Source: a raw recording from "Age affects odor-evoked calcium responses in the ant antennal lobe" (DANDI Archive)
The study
The authors image odour-evoked calcium in the antennal lobe of living clonal raider ants (Ooceraea biroi), and ask whether odour coding differs between young, nurse-like ants (about two weeks old) and older, forager-like ants (about two months old). Ants received five general odorants and two alarm pheromones at 3% or 48% in paraffin oil, or the solvent.

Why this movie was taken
It is one of many trials, not chosen for what it shows and possibly uneventful. An 18-day-old worker (clonal line B; ie1-DsRed, ObirOrco-QF2, 15xQUAS-GCaMP6s) was given 48% ethanol, a general odorant, triggered from 2.4 to 7.4 s. GCaMP6s reports calcium in Orco-positive olfactory sensory axons in the glomeruli. Right antennal lobe, two-photon; up is lateral, right anterior, though the picture may be rotated or mirrored. Top row: mean of 4 planes 25-70 µm deep; bottom: 4 planes 85-130 µm. Left: fluorescence, contrast set per row. Right: dF/F against the first 3 volumes (dark grey none, brighter a rise, black a fall). 40 volumes, 1.21 s apart, 0-47.18 s; 0.385 µm pixels. Only 8 of 33 planes are used, so some glomeruli are missed. Planes were aligned in x and y only; depth shifts can cause flicker or lobe-wide mottling, and bleaching slow dimming.

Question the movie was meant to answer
Does calcium in the antennal lobe change around the ethanol stimulus, and if so where, when and in which direction?

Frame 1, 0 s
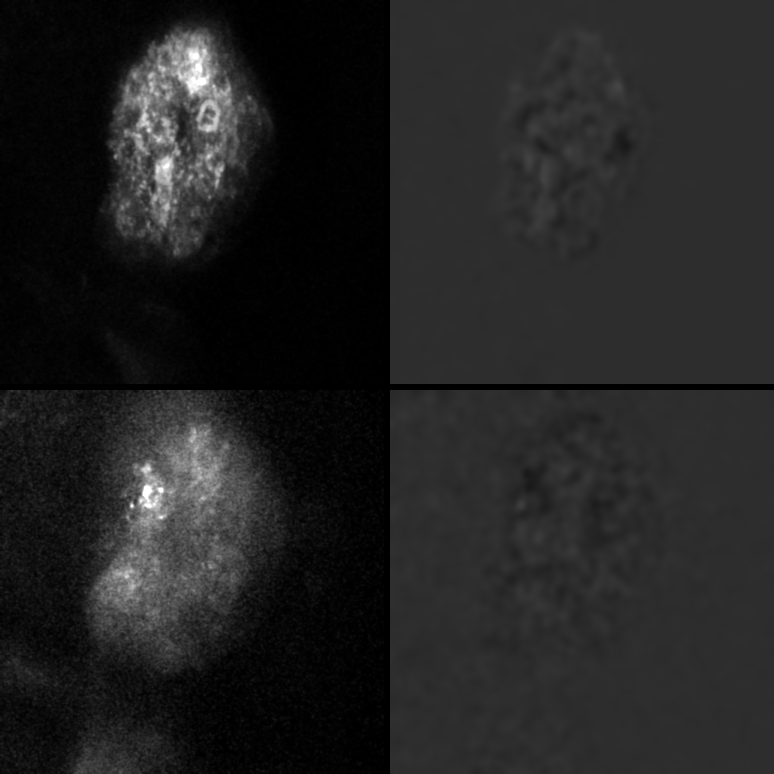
The antennal lobe is the ant's first olfactory relay. Sensory neurons in the antenna send axons here, and in insects generally those expressing the same receptor converge on one glomerulus, where they synapse onto projection neurons and local interneurons. Orco is the co-receptor that forms odour-gated cation channels with the tuned receptors. Odour binding depolarises the neuron, spikes reach the terminals and calcium enters; GCaMP6s reports that presynaptic calcium, not the output of the lobe. Clonal raider ants have about 500 glomeruli, so a general odorant such as ethanol might engage only a small subset, and the trial asks which axons, if any, respond.

The axons are now at rest, before the odour trigger. Their terminals fill the superficial lobe with packed, patchy fluorescence, including a ring-like profile that probably marks axons ending around the rim of a glomerulus. Brighter clusters, including a granular one in the deeper planes, could reflect dense innervation, more indicator or higher resting calcium; a single frame cannot separate these. The deeper neuropil looks hazier, probably from light scatter. dF/F is nearly flat, as expected since this volume contributes to its own baseline, and the faint mottling follows no glomerular outline, so it fits noise or slight movement better than activity.

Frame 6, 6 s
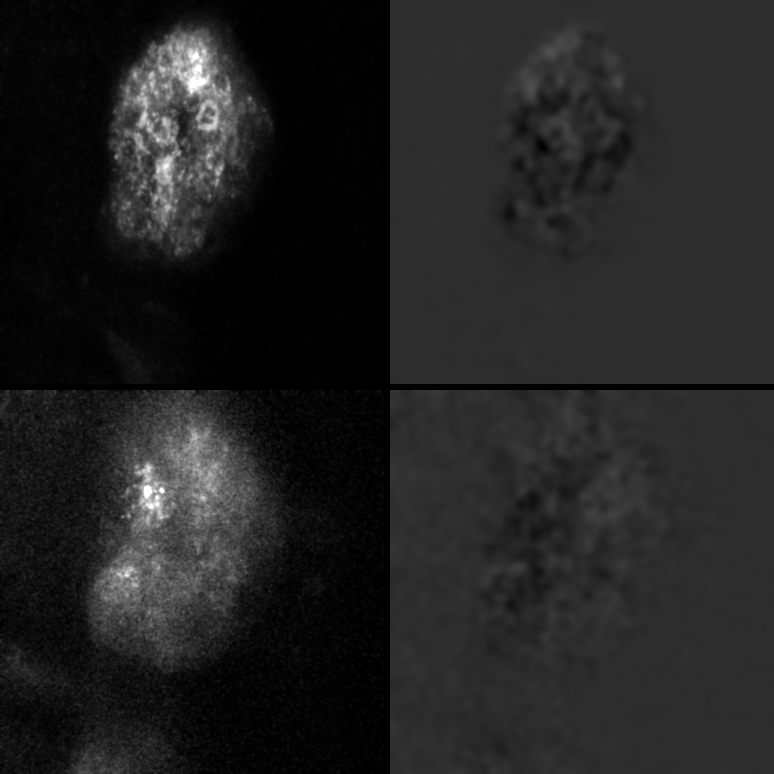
Some sensory axons probably begin to respond to ethanol at 6 s. Calcium rises in a broad patch of the lateral and posterolateral superficial lobe, by about 8% on average, while the rest of the superficial lobe is slightly dimmer than at the start. The patch was flat at 4.8 s, so the rise appears 2.4 to 3.6 s after the trigger. GCaMP6s usually reports strong firing within about a second, so odour probably took a second or two to reach the antenna. The rise is smooth and has no matching fall along its border, which favours calcium entry over displaced terminals. It spreads about 30 µm, too broad for one small glomerulus, so several neighbouring glomeruli are probably weakly driven. One volume cannot settle this.

Elsewhere in the superficial lobe, dF/F becomes mottled with falls from 3.6 s, in a nearly fixed pattern of fine patches and streaks rather than whole glomeruli. The pattern is largely the inverse of the mottling at about 1 s, before the odour, when the tissue briefly shifted. That volume is part of the baseline, so it leaves its negative imprint on later volumes, and the mottling need not mean lower calcium. Presynaptic inhibition by local interneurons could add a mild fall, but nothing here singles it out. The deep anterior brightening is too faint and diffuse to call activation.

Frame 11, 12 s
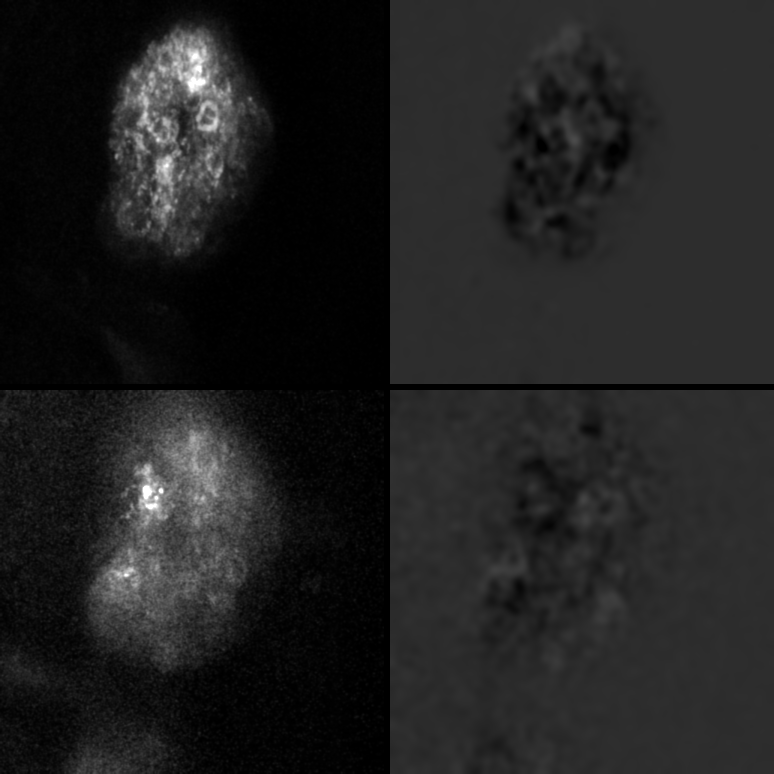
The lateral superficial axons are responding to ethanol, weakly. Calcium in the patch that brightened at 6 s stays about 10% above baseline from 7 to 10 s, while the rest of the superficial lobe is 3-5% below it. After the pulse ends at about 7.4 s the rise outlasts the odour by two to three seconds, halves by 11 s and is nearly gone by 12 s. A rise that starts and ends with the odour in one fixed region is what driven terminals should show. Another ethanol trial from this ant brightens the same region with the same timing, whereas its propionic acid trial does not, which argues against chance movement. Persistence past offset could reflect lingering odour, slow indicator decay or release from calcium stores, which in Drosophila sensory terminals adds a later component during 5 s odours (PMC3226658).

Elsewhere the superficial falls persist and are deepest at 12 s. Drift in depth and bleaching are likely causes, but lateral inhibition set off by the driven axons cannot be excluded. In the deep posterior cluster a thin arc of rise borders a fall, as when bright terminals are displaced.

A fainter rise of about 4% in the anteromedial deep lobe spans 6-11 s. It could mark weakly driven axons, but this ant's other ethanol trial lacks it.

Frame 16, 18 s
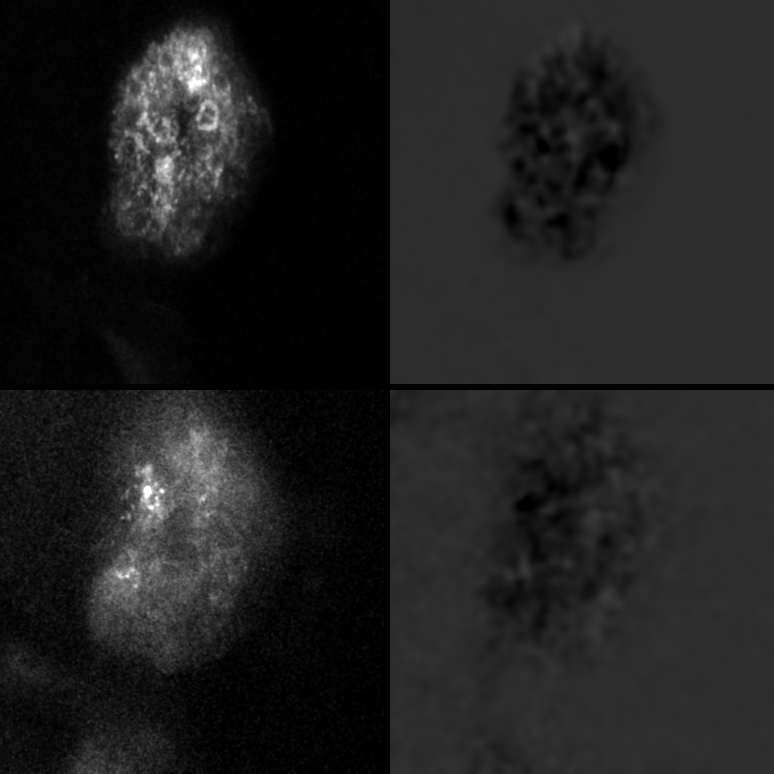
The sensory axons of the lateral superficial lobe are returning to rest. Their response is only 1-3% above baseline at 13-15 s and falls below it from 16 s, more than 8 s after the pulse, leaving only a trace at the lateral tip. The region remains less dim than the rest of the lobe, so a slow tail of calcium may persist, although uneven drift could leave the same difference. Odour responses in ants can take several seconds to return to baseline after the odour stops, as seen in Camponotus projection neurons (PMC2841603), so this decay is plausible.

Elsewhere the superficial lobe dims faster than before, to about 12% below baseline by 17-18 s, and the falls broaden in the deep lobe. Inhibition from lobe interneurons could contribute soon after a 5 s odour, but would probably be easing by now, so drift with bleaching remains the better account. The strongest superficial fall, near the anterior edge, is compact enough to suggest suppressed terminals in one glomerulus, but it has been in place since early in the pulse and does not recover.

The anteromedial deep rise fades into the baseline by about 14 s. The deep posterior arc lasts to about 17 s, then breaks into streaks as the bright granules rearrange, again pointing to displaced terminals rather than calcium entry.

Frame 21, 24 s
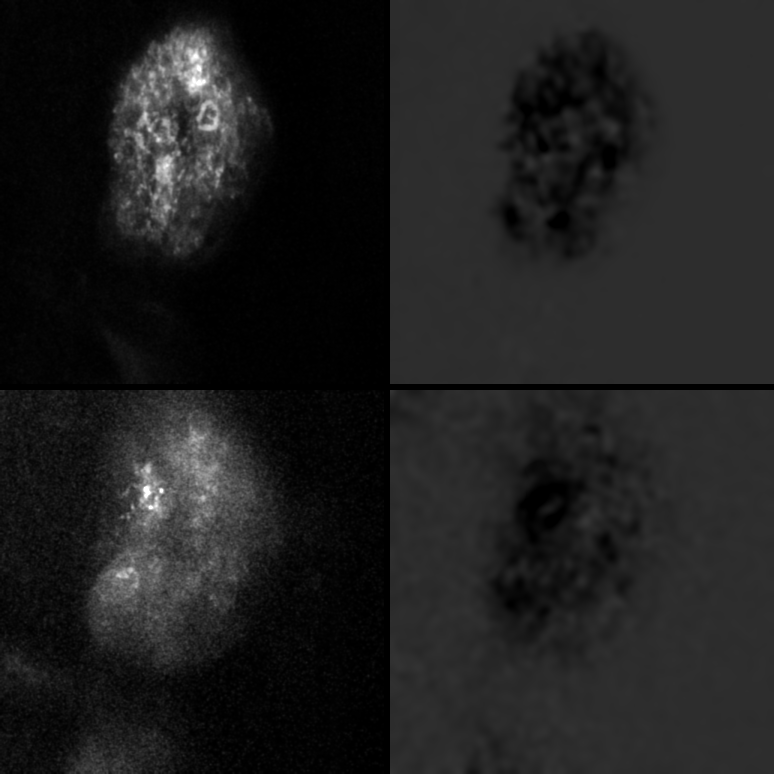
The lateral superficial axons have finished their response and now dim with the rest of the lobe, and no new odour-evoked rise appears, nearly 17 s after the pulse ended. The clearest change is in the deep lobe, where the fall over the lateral of the two granular posterior clusters deepens and by 24 s encircles a short, less affected streak. The cluster's brightest granules also look rearranged, so its terminals are probably shifting out of the sampled planes. Slow suppression of one glomerulus's axons could darken the same place, but would not readily explain the changed granule pattern or such late deepening.

In the superficial lobe, the falls fluctuate from volume to volume. The compact anterior fall is strong at 23 s but smaller at 24 s, which fits small depth shifts better than steady inhibition. The anteromedial deep tissue lies at or just below baseline, less dim than its surroundings but no longer raised.

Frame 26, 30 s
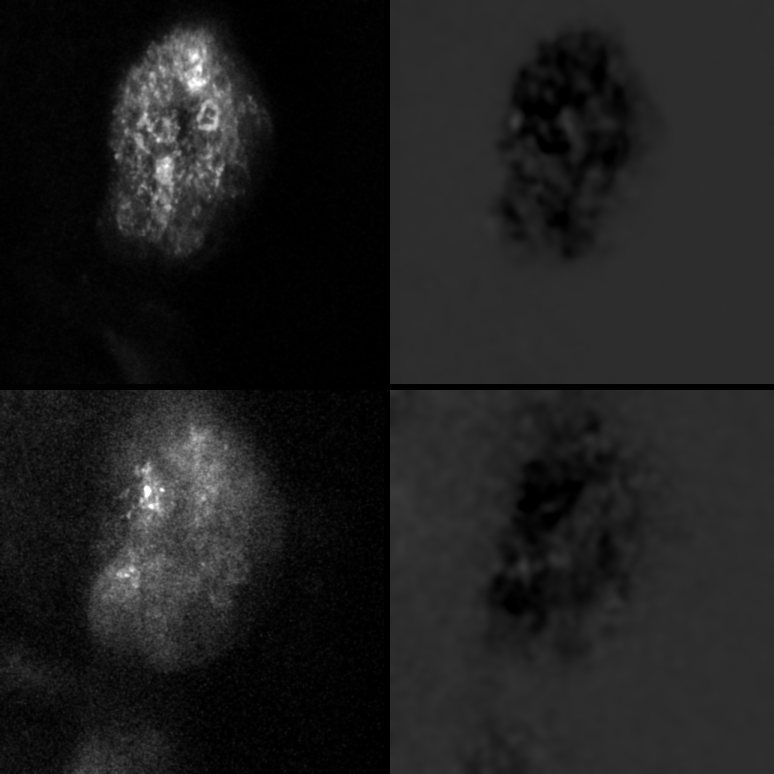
The sensory axons show no second calcium rise that could be tied to ethanol, about 23 s after the pulse ended. At 27 s the falls deepen across most of the superficial lobe and in the deep lobe too, then partly ease by 28-30 s. Bleaching does not reverse, and a dip this late and widespread is hard to tie to the odour. The outlines of the central superficial terminals also change in that volume, so the tissue probably shifted briefly in depth. A spontaneous drop in terminal calcium across many glomeruli is less likely.

A small spot at the posterior edge of the superficial lobe appears abruptly at 29 s, about 9% above baseline. Its onset just after the shift suggests bright terminals that settled into the sampled planes, though spontaneous firing in a few axons could look alike.

In the deep lobe, the fall around the lateral granular cluster spreads, leaving only a trace of the less affected streak by 30 s. Beside the medial cluster, a small, weak rise emerges at 29-30 s, bordering a strong fall, while the cluster's granules change arrangement. This pairing suggests displaced terminals rather than a newly activated glomerulus. The slower deep darkening probably combines drift with bleaching; prolonged presynaptic suppression cannot be excluded.

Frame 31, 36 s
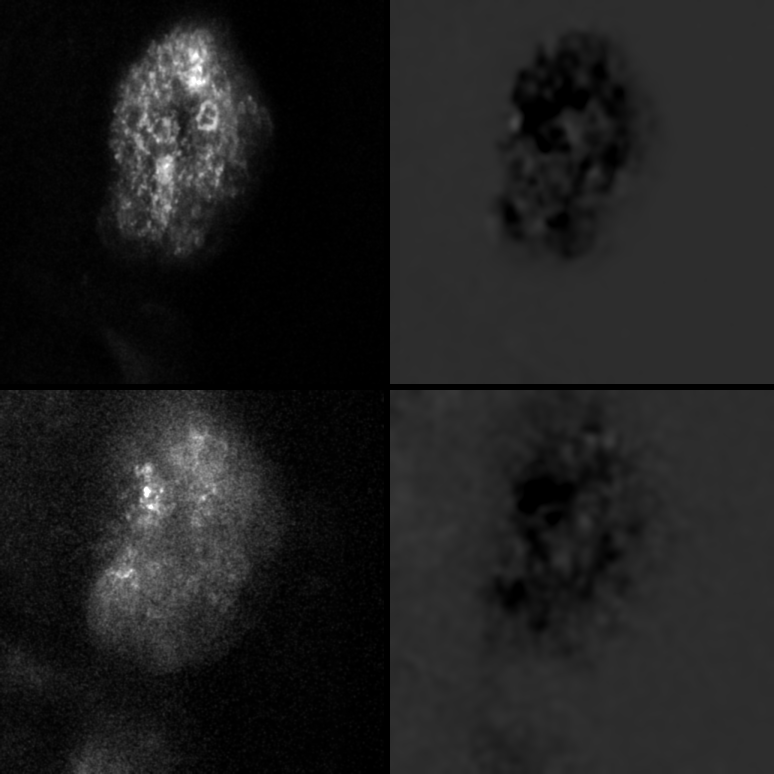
The sensory axons show no new odour-evoked calcium rise, nearly 29 s after the pulse ended, and the lobe's overall brightness stays level. The small rise beside the deep medial cluster lengthens into a thin streak at 31-35 s, then largely fades by 36 s as the cluster's granules line up differently. Displaced terminals explain this better than a glomerulus becoming active, although brief spontaneous firing in a few axons is possible.

Around the deep lateral cluster, the fall contracts into a compact, very dark patch by 35-36 s. The less affected streak within it, which I described as nearly lost at 30 s, is visible again from 31 s, so its disappearance was not lasting. Such reshaping is hard to reconcile with steady suppression of one glomerulus.

In the superficial lobe, the falls persist laterally and sharpen into small patches medially, while the ring-like terminals keep their form. The small posterior-edge spot holds at 12-14% above baseline, probably terminals that remain in the sampled planes. Since mean brightness has stopped falling, steady bleaching alone does not explain these local changes; displacement remains the likeliest account, and lasting presynaptic inhibition is not excluded.

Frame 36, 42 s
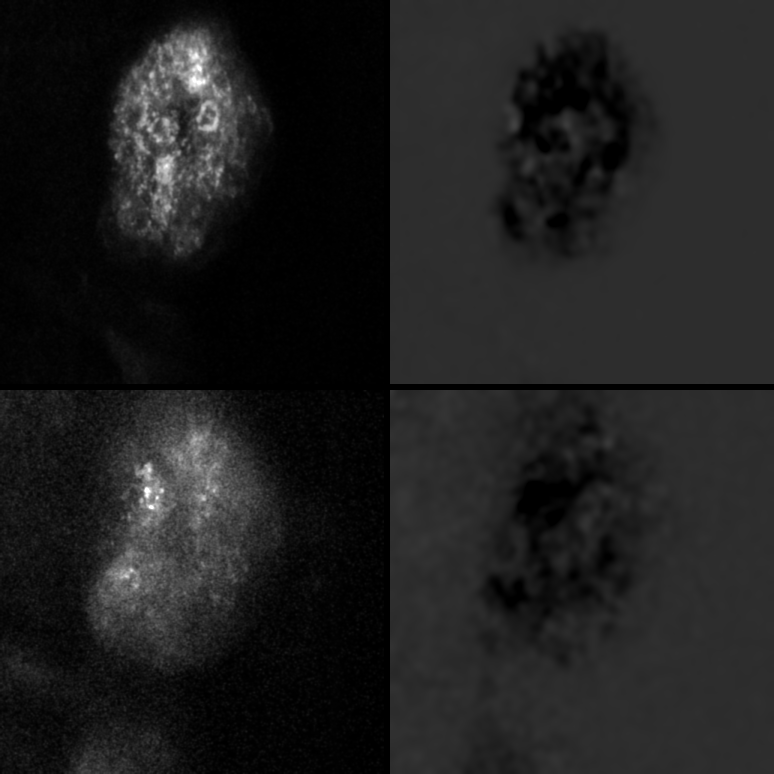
The sensory axons show no new calcium rise that could be tied to ethanol, about 35 s after the pulse ended, and the falls in the lobe largely hold their pattern. A response this delayed would be hard to attribute to ethanol anyway.

In the superficial lobe, the compact anterior fall is strong again at 42 s, while the ring-like terminals nearer the centre look more complete. Both changes fit slightly different tissue entering the sampled planes. The posterior-edge spot stays about 12% above baseline, too steady to look like bursts of spontaneous firing. In the deep lobe, the dark patch by the lateral cluster shrinks somewhat around 39-40 s and broadens again by 42 s, and the medial cluster's line of terminals breaks into separate granules. Neither resembles smooth recovery from presynaptic inhibition.

A faint fall also lies in tissue medial to the lobe, where inhibition of glomerular terminals is an unlikely cause. Drift and earlier bleaching therefore probably account for much of the dimming, though they could mask a small, lasting suppression.

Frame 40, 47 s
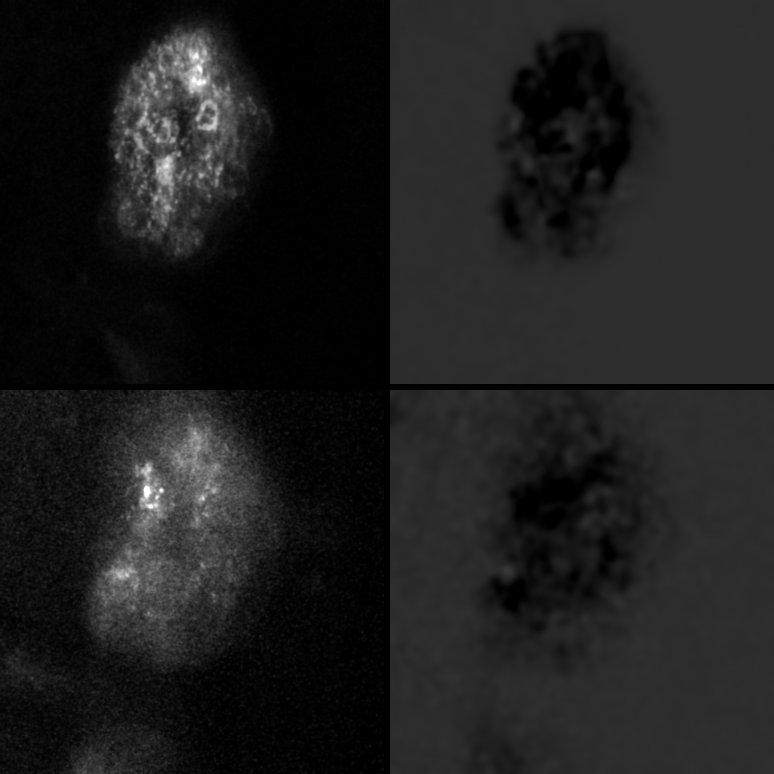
The recording ends with the sensory axons well past their brief ethanol response and the lobe dimmer than at the start, almost 40 s after the pulse. In the superficial lobe, falls deepen by 46-47 s, to about 20% in mean brightness, and merge laterally and along the anterior side, while the more central ring of terminals, fuller at 42 s, looks broken again. The posterior-edge spot fades too. These reversals fit slightly different tissue being sampled, on top of bleaching.

In the deep lobe, a small rise reappears at 46-47 s on the lateral border of the dark patch by the medial cluster, whose granules have merged into a short bright bar. A similar pairing appeared around 30-35 s, so the same terminals are probably being displaced repeatedly; spontaneous firing in a few axons is less likely.

Overall, this trial gives one probable odour-locked change: a weak calcium rise of about 10% in lateral superficial axons, from 6 s to about 12 s. No fall can be assigned to ethanol. Responses in unsampled planes remain possible, and drift could hide small ones or mild presynaptic inhibition.

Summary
Orco-positive sensory neurons carry odour signals from the antenna to glomeruli in the antennal lobe. Odour-gated channels depolarise these neurons, spikes invade their terminals and calcium enters, which GCaMP6s reports before the signal passes to projection neurons and local interneurons.

At rest (0 s) the terminals formed packed, patchy neuropil with ring-like profiles superficially and granular clusters deeper. During ethanol (2.4-7.4 s) calcium rose weakly in lateral and posterolateral superficial axons: about 8% at 6 s and 10% from 7 to 10 s, back near baseline by 12-15 s. Elsewhere, patchy falls spread from 3.6 s, dimmed fastest from about 10 to 17 s, levelled off from 28 to 42 s and deepened at 47 s. Part of their fine pattern is the inverse of a tissue shift at about 1 s, inside the baseline. The falls also deepened around the deep granular clusters (24-36 s), where granules rearranged and small rises and falls appeared in pairs. These fit depth drift plus bleaching better than a sensory response, though presynaptic inhibition is not excluded.

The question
Probably yes: calcium changes around the stimulus, upward, in the lateral and posterolateral superficial lobe. The rise is first clear at 6 s, 3.6 s after the trigger, holds to 10 s and is nearly gone by 12 s, while the rest of the superficial lobe falls by 3-8%. It is weak and spans about 30 µm, so probably several glomeruli. A second ethanol trial in this ant shows the same region and timing, and its propionic acid trial does not. There is no solvent trial here, so an air or solvent contribution is not ruled out. A fainter deep anteromedial rise of about 4% (6-11 s) is not repeated in that second trial. The falls outlast the odour by almost 40 s without recovery, so none can be assigned to ethanol. Mild inhibition and responses in unsampled planes remain possible.

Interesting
1. Some superficial terminals form rings, one sharply defined from 0 to 47 s. Sensory axons may end around a glomerular rim, leaving a core for other neurites; in honeybees, axons from one sensillum type keep mainly to the outer regions of glomeruli (PMC4148592). I am confident of the ring, moderately of this reading. Full stacks with synaptic and projection-neuron labels would test it.

2. Axons in the deep posterior clusters carry unusually bright granules. These could be large boutons, terminals with high resting calcium, or indicator aggregates; I cannot tell which. A co-expressed calcium-insensitive membrane marker, electron microscopy, and recordings after silencing antennal input would separate them.

3. The lateral rise is faint here, but in two other young ants ethanol drives much stronger, more compact rises in the lateral superficial lobe with similar timing. The same receptor class may be driven in all three, with this ant's planes missing the most active glomeruli, or its antenna receiving less odour or responding less. I have moderate confidence in a shared site, low in any cause. All 33 planes, repeated ethanol and solvent trials, a depth-corrected reference fluorophore and matched glomeruli across ants would test this.

